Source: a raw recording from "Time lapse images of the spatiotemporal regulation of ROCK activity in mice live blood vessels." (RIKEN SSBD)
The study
Subcutaneous arterioles of living mice were imaged by two-photon microscopy before and after focal laser ablation, a model of vasospasm. Mice expressed FRET biosensors for ROCK, ERK or PKA, or a calcium sensor in smooth muscle; some were given drugs.

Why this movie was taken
It is one of several PKA-sensor ablation recordings; no drug is listed. One optical plane, 145 x 36 µm (0.284 µm/pixel), 39 frames 5.01 s apart, 0 to 189 s. Top: grey, total sensor fluorescence (structure, not activity); blue, second-harmonic signal of collagen or striated muscle (inferred). Bottom: FRET/CFP ratio over its baseline median in bright cells, blue 0.8 through green 1.05 to red 1.3 (higher = more PKA activity), dimmed where signal is weak, grey where a detector saturated. Frames 1-10 are baseline; 11-14 are black (no images). Ablation, not filmed, is inferred to fall in this pause; imaging resumes at frame 15 (69 s). The sensor is not specific to smooth muscle. Ratios are uncalibrated, unreliable in burned tissue and flowing blood, and can shift with focus. Oblique streaks in the lumen are probably moving blood cells. Images are smoothed, without motion or focus correction.

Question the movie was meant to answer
Do PKA activity and the vessel's shape change after focal laser ablation, and if so where and when?

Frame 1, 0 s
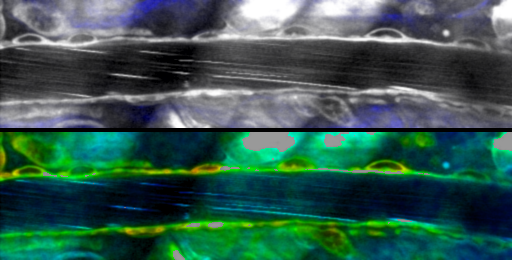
The system is a small living arteriole that controls flow through the tissue by changing its calibre. Flattened endothelial cells normally line the lumen, and contractile mural cells wrap them. Here both are pressed into a thin, sensor-bright wall. The dark-centred bodies bulging outward along it are probably mural or perivascular cells, with sensor-poor nuclei; the sensor alone cannot identify them. Around the vessel lie other sensor-expressing cells and fibrous or muscular tissue with second-harmonic signal.

In arterial smooth muscle, calcium drives myosin phosphorylation, and ROCK sustains it by restraining myosin phosphatase. cAMP activates PKA, which generally favours relaxation by lowering calcium and opposing RhoA–ROCK. Focal injury could provoke spasm, so the test is whether PKA falls, permitting constriction, or rises, perhaps as a brake or an injury response.

At baseline the vessel is open: its walls run smooth and nearly parallel around a lumen roughly 15 µm wide, without a local pinch, and long streaks suggest brisk flow. The wall and its bulging cells read mostly slightly above the reference ratio, with some higher patches, while much of the neighbouring tissue reads lower. Because the ratio is uncalibrated and parts of the wall saturate, this may reflect cell type or sensor level rather than higher PKA activity. Each cell's own later change will be more informative.

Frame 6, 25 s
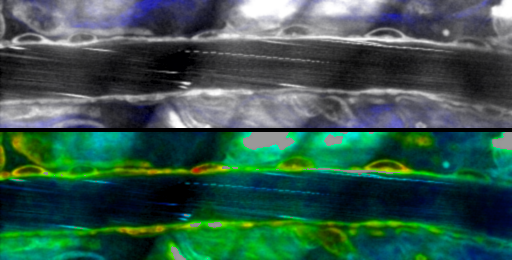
The arteriole holds a steady resting calibre through these 25 s. Both walls keep their course around a lumen still about 15 µm wide, with no slow constriction-relaxation cycle and no local pinch. The contractile cells are therefore probably holding a constant tone, their calcium-driven and ROCK-supported force balanced against blood pressure and relaxing signals such as cAMP–PKA. Blood keeps flowing, since a fresh set of streaks crosses the lumen in every frame.

The PKA ratio is also stable. The wall and its bulging cells stay above the neighbouring tissue, with no wave or spreading change. One small spot in a flattened cell on the upper wall reads highest at 25 s, but it was already among the higher patches and varied between frames, so it is probably noise or a slight focus shift rather than a PKA pulse. This steadiness means that a sustained, wall-wide change after the injury would stand out from resting fluctuation.

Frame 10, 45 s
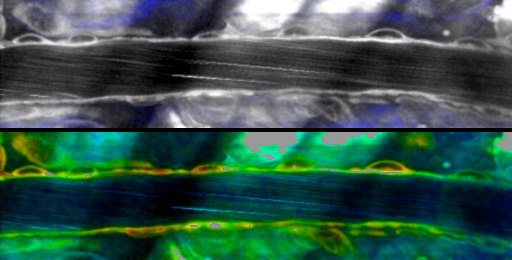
The arteriole stays at rest to the end of the baseline. Its lumen is still about 15 µm wide and its walls keep their course, so the contractile cells are neither shortening nor giving way. Blood still flows, with different streaks in every frame. The brightest are probably sensor-carrying white cells or platelets, although the tissue's signal could contribute.

PKA activity shows no sustained rise or fall. The flattened upper-wall cell that peaked at 25 s fluctuates and ends slightly lower, while a patch along the opposite wall stays high. Neither change spreads to neighbouring cells, which argues against a coordinated cAMP–PKA response.

One slow drift matters for later comparisons: the saturated part of the tissue above the vessel enlarges, and the central bulging cell on that side loses definition. The tissue has probably shifted slightly through the focal plane, so a small ratio change in one cell after the injury would be weak evidence of PKA signalling.

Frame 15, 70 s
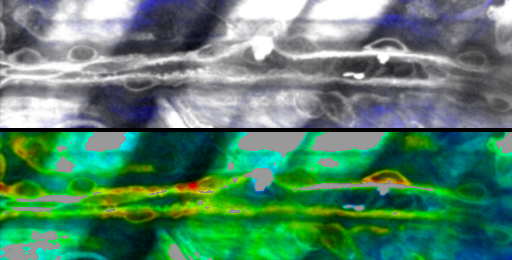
The arteriole has gone into spasm. During the unfilmed 25 s gap, both walls moved inward, cutting the roughly 15 µm lumen to about half on one side of the probable burn, a saturated clump in the upper wall, and to a narrow slit on the other. Narrowing across the whole view suggests a spreading signal, probably depolarization and calcium entry or released ATP, rather than only local heat shrinkage. The wall is thicker and its inner edge irregular, while several bulging cells look rounder, as expected when contractile cells shorten and the lining folds. Pressure loss or a focal shift could contribute.

The flow streaks have vanished, so flow has probably slowed greatly or stopped; bright bodies in the lumen may be trapped blood cells, platelets or debris.

PKA shows no wall-wide fall or surge. One patch beside the burn reads higher and an end bulging cell lower, but focus and saturation changed too. Constriction therefore does not visibly require a large PKA drop, although a brief change could have been missed.

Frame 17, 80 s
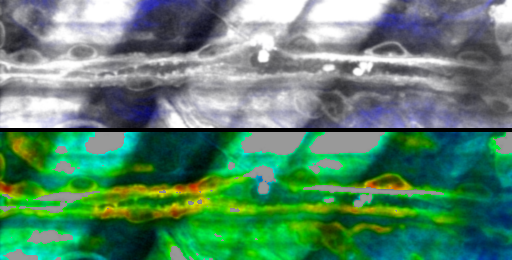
The spasm is still deepening beyond the burn, while the slit segment has about reached its tightest and hardly changes. On the side where the lumen had kept about half its width, it loses roughly 2 µm in 10 s as both walls move inward, the upper one slightly more. On the other side it remains a slit with a beaded inner edge. Mural cells are therefore probably still shortening beyond the burn and holding force in the slit, where the lining stays buckled, sustained by calcium entry and ROCK, although some cells are losing definition as focus shifts.

Normal flow has not returned. The bright bodies, one of them earlier against the upper wall, now lie free in the lumen and have crept about 5 µm toward the burn in 10 s. The closing wall may be squeezing out residual plasma, or a trickle may persist.

PKA barely changes. A few patches along the slit segment look higher, but the walls as a whole gain no more than about 0.03 in ratio, hardly above their resting fluctuation, and compaction, focus or saturation could account for that. The vessel tightens without an evident fall in PKA, and a cAMP-driven brake is not yet visible either.

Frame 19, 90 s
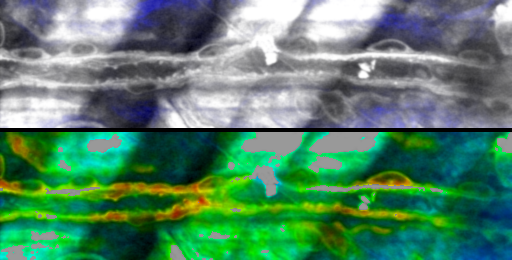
The arteriole begins to reopen on both sides of the burn together. The turn comes at 85 s, when the walls start to part, and by 90 s they stand roughly 2-3 µm farther apart than at 80 s in most of the former slit and beyond the burn, giving lumens of about 4-6 µm. Both walls move outward and thin while the folded lining spreads smooth. Next to the burn the vessel has not opened: it still tapers and keeps a beaded edge. A widening shared by two separated segments suggests that mural cells along the vessel are losing force at the same time and yielding to blood pressure. A focus shift may contribute, though neighbouring tissue barely moves.

Flow has not clearly recovered. The main cluster of bright bodies stays, shifting about 1 µm away from the burn, so that segment is probably still nearly stagnant; a smaller body has disappeared.

PKA stays high in patches along the former slit and creeps up near the burn, without a jump at reopening. The rise is so small, and so nearly simultaneous with the widening, that it cannot be said to come first. It is compatible with a cAMP–PKA brake but gives little support for one.

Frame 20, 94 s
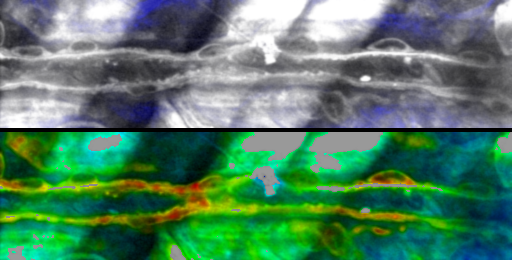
The arteriole keeps reopening, so the widening at 90 s was more than a momentary flicker. The former slit segment grows from about 5 to 7-8 µm as both walls move apart, thin and lose part of their saturated signal. Beyond the burn the lumen gains roughly 1 µm. The mural cells are probably still yielding to blood pressure, but the lumen remains below its resting 15 µm. Next to the burn, on the former slit's side, the vessel stays tapered and ragged, consistent with lasting contraction or heat-stiffened tissue there.

The lumen's contents move again: the bright cluster is replaced by one body against the opposite wall, and small bodies appear in both segments. Some fluid is therefore moving, though the long baseline streaks have not returned.

PKA rises further around the taper, including a newly high patch in the upper wall, while the widening walls mostly hold. High PKA thus coincides with the tightest site, which could reflect a local injury-driven cAMP brake, but compacted or damaged tissue could mimic it.

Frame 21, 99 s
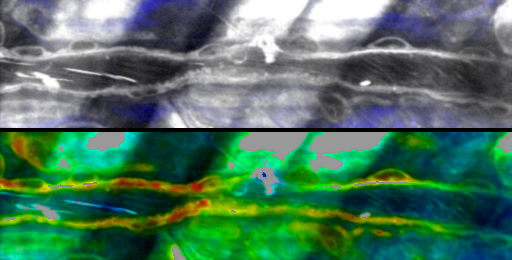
Blood flow returns as the arteriole keeps dilating. Long streaks reappear in the former slit segment and fine oblique ones beyond the burn, both absent at 94 s. They slope the same way as at rest, so blood has probably resumed its original direction. Streaks stretch along the vessel when blood moves fast and steepen when it moves slowly. Those in the former slit are nearly axial, whereas those beyond the burn are much steeper than at rest, so flow there is probably still sluggish. The lumen widens by roughly 1-2 µm to about 9 µm in each segment. Its walls smooth out and the bulging cell beyond the burn flattens slightly, as expected if yielding mural cells are stretched by returning pressure. Small bodies in that segment are gone, probably washed away, but one stays against the opposite wall despite the flow and is probably an adherent blood cell, platelet clump or debris.

The walls at the taper also separate, which argues against fixed heat-stiffening there, although the vessel beside the burn remains narrow and hazy.

PKA stays high along the former slit and taper, but eases slightly in the bulging cell and opposite wall beyond the burn. Dilation therefore continues without a marked general PKA rise; thinning or focus could explain the local dip.

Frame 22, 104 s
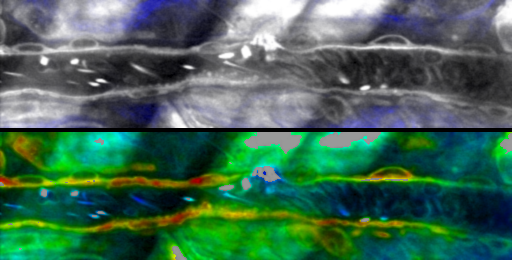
The arteriole keeps dilating, and the tight site beside the burn now opens. Both main segments gain roughly 1-2 µm, to about 11 µm. The taper widens more, to about 7-8 µm, and its hazy interior clears into a visible channel. This further weakens the idea of fixed heat-stiffening there: the mural cells were probably still contracted and are now yielding to pressure.

Blood keeps moving, but unevenly. In the former slit segment the long streaks give way to short streaks and compact bodies, while curved, looped outlines beyond the burn look like blood cells moving slowly or swirling past the injury. Compact bodies also sit just beside the burn, possibly platelets or white cells gathering there, but one frame cannot show adhesion. The body on the opposite wall stays put, moving outward with it, which supports attachment.

PKA stays high along the former slit and taper without a clear further rise. Dilation is therefore continuing alongside sustained PKA, though the shrinking saturated tissue suggests some focus shift.

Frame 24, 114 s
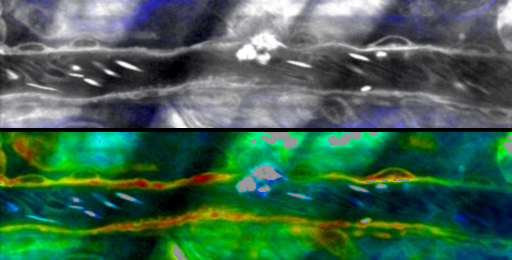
Cells or platelets are now gathering at the injury as flow recovers. The separate bright bodies beside the burn become a lobed mass joined to its lumen-facing side, which enlarges by 109 s and remains at 114 s despite the moving blood. This is probably an early platelet-rich plug, perhaps with white cells, although burn debris could contribute. The single body on the opposite wall also stays fixed, further supporting adhesion.

The looped outlines beyond the burn persist at 109 s, then give way to straighter oblique streaks, so swirling or sluggish blood is again being carried along. Dilation slows to less than about 1 µm in the main segments, while the taper gains roughly 2 µm and nears 10 µm as its mural cells yield.

PKA rises stepwise in the upper wall just beyond the burn and in its bulging cell, reversing the earlier easing, and also increases along the opposite wall at the taper. The wall is opening here, so compaction explains this poorly; a cAMP response near the injury is plausible, but focus drift remains possible.

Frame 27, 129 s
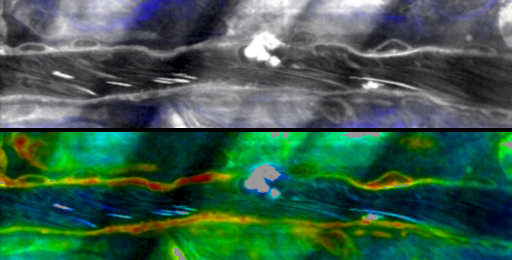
Part of the arteriole beyond the burn tightens again, ending its uniform dilation. From 114 to 124 s the upper wall bows inward beneath the bulging cell, which becomes more peaked, and the shape then holds. The lumen there loses roughly 2 µm, while the wall nearer the burn stays bowed outward and the former slit segment changes little. One or a few mural cells have probably re-contracted, although uneven stretch or a focus shift could contribute.

PKA remains high in this bulging cell and along the opposite wall, so a high ratio does not guarantee local relaxation. Between that cell and the burn the upper wall falls back, so the 114 s rise there was short-lived.

The injury mass compacts, as a consolidating platelet plug might. A small clump lingers at the opposite wall at 119-124 s; by 129 s it has apparently joined the adherent body farther along. Curved outlines persist to 124 s, then long, aligned streaks pass the burn, suggesting faster, more orderly flow.

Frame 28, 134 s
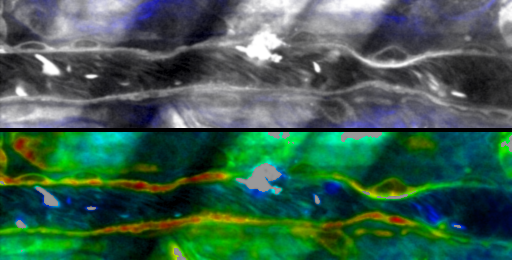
The arteriole now clamps down at the re-tightening site beyond the burn. Within one 5 s step the upper wall and its bulging cell dip into the lumen while the opposite wall arches up to meet them, cutting the channel from about 10-11 to 6 µm. The former slit segment stays near 12 µm, so this is a local spasm, probably a short group of mural cells encircling the vessel that re-contracted together. The two-sided inward movement makes uneven stretch of one wall less likely.

Flow has probably slowed, as long aligned streaks give way to shorter streaks and compact bodies on both sides of the burn. The body on the opposite wall is gone from its site, so its adhesion was not lasting; bodies lying past the constriction could include its fragments.

The bulging cell's PKA ratio eases while a patch on the wall opposite rises. A weakened PKA brake in that cell is possible, but growing saturation there and the opposing change argue against a simple link.

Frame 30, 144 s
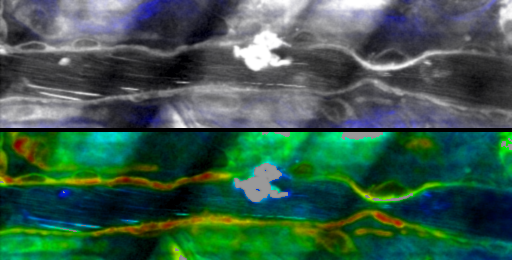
The local spasm beyond the burn holds and tightens a little. Its narrowest point falls from about 6 to 4-5 µm, while the former slit segment stays near 12-13 µm. The mural cells encircling this site are therefore probably sustaining contraction rather than twitching.

Blood nevertheless speeds up again. By 139 s fine, nearly axial streaks replace the steep streaks and compact bodies of 134 s, and they persist at 144 s, so this constriction alone did not cause that slowing. Hazy outlines just past the pinch may be cells swirling in its wake.

The injury mass grows stepwise, bulging roughly 2-3 µm farther into the lumen and extending a lobe toward the pinch. It is probably recruiting platelets from the renewed flow, which reverses its earlier compaction; rearrangement or focus could contribute.

PKA eases further in the bulging cell but stays high on the wall opposite. The two sides contract together despite differing ratios, so local PKA does not simply track constriction.

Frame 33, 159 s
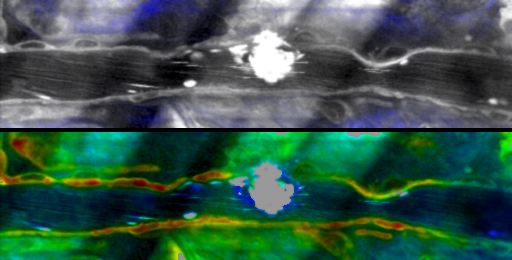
The local spasm beyond the burn lets go while the injury mass becomes the new obstacle. The release is staggered: the far end of the contracted segment already widens slowly from 144 s, while the pinch itself stays at about 4 µm through 154 s, then widens within 5 s to roughly 7 µm. The opposite wall flattens by about 2 µm at the pinch, whereas the bulging cell's side retreats only about 1 µm and stays dipped. Neighbouring mural cells have therefore probably relaxed at different times and by different amounts.

The mass rounds up and extends about 3 µm farther, leaving only some 2 µm between it and the opposite wall. Blood still streams past, and could also pass above or below this plane. On the former slit's side, small bodies hold position at both walls from 154 to 159 s and fragments join the mass's flank, as expected if flowing blood is delivering platelets or white cells to damaged lining.

PKA stays high along the opposite wall as it relaxes and stays low, without a further fall, in the bulging cell that remains dipped. This fits a brake, but that wall also read high while contracted.

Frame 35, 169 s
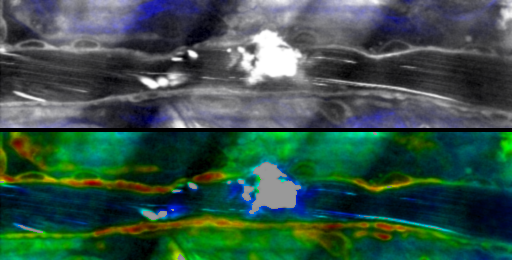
The local spasm beyond the burn keeps releasing, and its two sides now relax together. The narrowest point widens from about 7 to 9-10 µm over two frames. The dipped upper lining becomes a shallow notch with its bulging cell domed outward again, and the opposite wall straightens slightly. The mural cells there are probably losing force and yielding to pressure, while the former slit segment holds its calibre.

The injury mass is reshaped rather than enlarged. Its main body retreats about 1-2 µm from the opposite wall and shifts toward the opening spasm site, while its other flank breaks into ragged lobes. Blood shear probably deforms this loose plug. Long streaks along the opposite wall past the mass suggest brisk flow through the remaining gap.

Adhesion is transient on the former slit's side: the body on the opposite wall is gone by 164 s, and a new cluster appears nearby in the lumen at 169 s.

PKA stays high in both walls there and opposite the spasm. The bulging cell's slight rise at 169 s follows the relaxation's start, so it is weak evidence for a PKA trigger.

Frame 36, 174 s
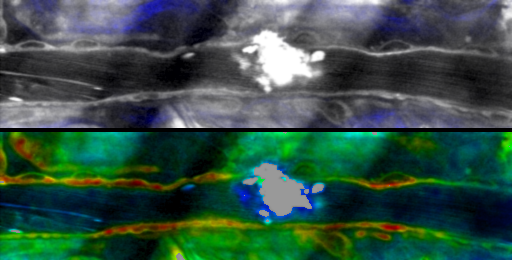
The re-contracted segment beyond the burn relaxes almost completely, while the injury mass swings across the lumen. At the former pinch the upper lining's notch becomes shallower, the bulging cell flattens and the opposite wall moves outward, giving about 11 µm, still below the resting 15. Mural cells on both sides are probably still yielding to pressure.

PKA now reads higher in the wall beneath the bulging cell, while the wall facing it simply stays high. The upper-wall rise that had become evident by 169 s has therefore strengthened as relaxation proceeds, although the outer part of the bulging cell shows no clear rise. This fits cAMP–PKA supporting dilation, but it still follows the start of widening, and wall movement or focus could contribute. The patch between the former slit and the burn eases slightly.

The mass sheds or redraws its ragged flank, sends a lobe toward the spasm site and drops a small fragment almost onto the opposite wall. The 169 s cluster is gone and the upper-wall body is reduced to a sliver, probably carried off by flow, as fine axial streaks still fill the lumen.

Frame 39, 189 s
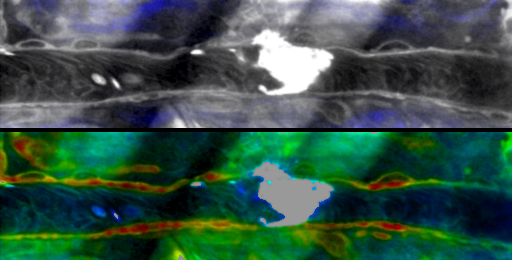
The injury plug now appears to block the arteriole in this plane while its mural cells remain relaxed. Lobes collect on the plug's former-slit flank at 179 s and merge by 184 s, when the plug reaches the opposite wall. By 189 s it has spread a foot along that wall. Platelet recruitment and compaction probably bridged the gap, although burn debris may contribute.

Blood still streaks at 184 s although the plug already touches both walls, so some must then pass outside this plane. By 189 s curved outlines and compact bodies replace the streaks on both sides, so flow has slowed sharply. The walls barely move and the former pinch holds about 11-12 µm, so obstruction explains this better than renewed spasm. Flow slowed in a similar way at 134 s, before any bridging, and had recovered by the next frame, so this single frame cannot show lasting arrest.

PKA stays high along both walls and is as high as at any time in the walls flanking the former pinch, now wide open. Sustained PKA thus accompanies the late dilation, but earlier contraction at high ratios, and possible focus effects, leave its causal role unproven.

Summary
The arteriole sets flow by balancing mural-cell contraction, driven by calcium and sustained by ROCK, against blood pressure and relaxing signals such as cAMP–PKA. Through 45 s it held a roughly 15 µm lumen with brisk flow and a stable PKA ratio. By 70 s, after the unfilmed ablation, the whole visible segment had constricted, to a slit on one side of the burn, and flow streaks had vanished. The spasm was tightest at 75-80 s. From 85 s both sides reopened together at about 0.3-0.4 µm/s; flow returned at 99 s, still sluggish beyond the burn, and the lumen reached about 11 µm at 104 s, with the tightest site opening last. Beyond the burn, one segment tightened again from about 119 s, clamped at 134 s, narrowed to about 4 µm, then released from 159 to 174 s. Meanwhile a mass, probably platelet-rich, grew from the injury from 104 s. It reached the opposite wall at 184 s, and flow slowed sharply by 189 s although the walls stayed relaxed.

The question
The movie answers partly. Shape clearly changes: compare 0 s with 80 s (spasm along the whole view), 104 s (reopening) and 144 s (local re-contraction). The PKA ratio probably rises too: barely by 80 s, mainly between about 90 and 115 s as the vessel reopens, then stays up along much of both walls to 189 s, by roughly 0.05-0.15 where it is clearest, against 0.05 or less in neighbouring tissue. No wall-wide fall accompanies constriction. The rise does not clearly precede reopening, walls also contracted while reading high, and the bulging cell's late rise followed the start of relaxation. Three companion ablations, also without drug, show a sustained patchy rise over tens of seconds, much larger in two of them, which makes a real injury response more likely. The ablation gap, wall compaction, saturation, focus drift and lack of an unablated control leave timing and cause unproven.

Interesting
First, PKA rises without simply tracking calibre: here it accompanies dilation, but in the companions segments turn high while still narrow. It may be a brake that builds slowly, or a consequence of contraction itself: in human coronary smooth muscle, store-operated calcium entry raises cAMP through soluble adenylyl cyclase and activates PKA (PMC6514005). The rise is likely; its source is a guess. Combined calcium and PKA imaging with inhibitors of that cyclase or of PKA would separate these.

Second, a short segment re-contracted after general dilation, on both walls at differing PKA ratios. It probably lies downstream of the injury, since a clump moved from the burn toward it between 119 and 129 s and the mass later leaned the same way. Platelet products such as serotonin or thromboxane, returning flow, or a local calcium wave could trigger it. I am confident of the contraction, but not the trigger. Simultaneous calcium imaging, with platelet depletion or receptor blockers, would separate these.

Third, the injury mass grew, compacted, deformed and finally bridged the lumen as flow slowed, so thrombosis may replace spasm as the obstacle. I am moderately sure it is a platelet plug: similar masses appear at the burn in two companions, and one is swept away. Burn debris may contribute, blood could pass outside the plane, and an earlier slowing at 134 s recovered. Platelet labelling, antiplatelet drugs and volumetric flow imaging would test it.

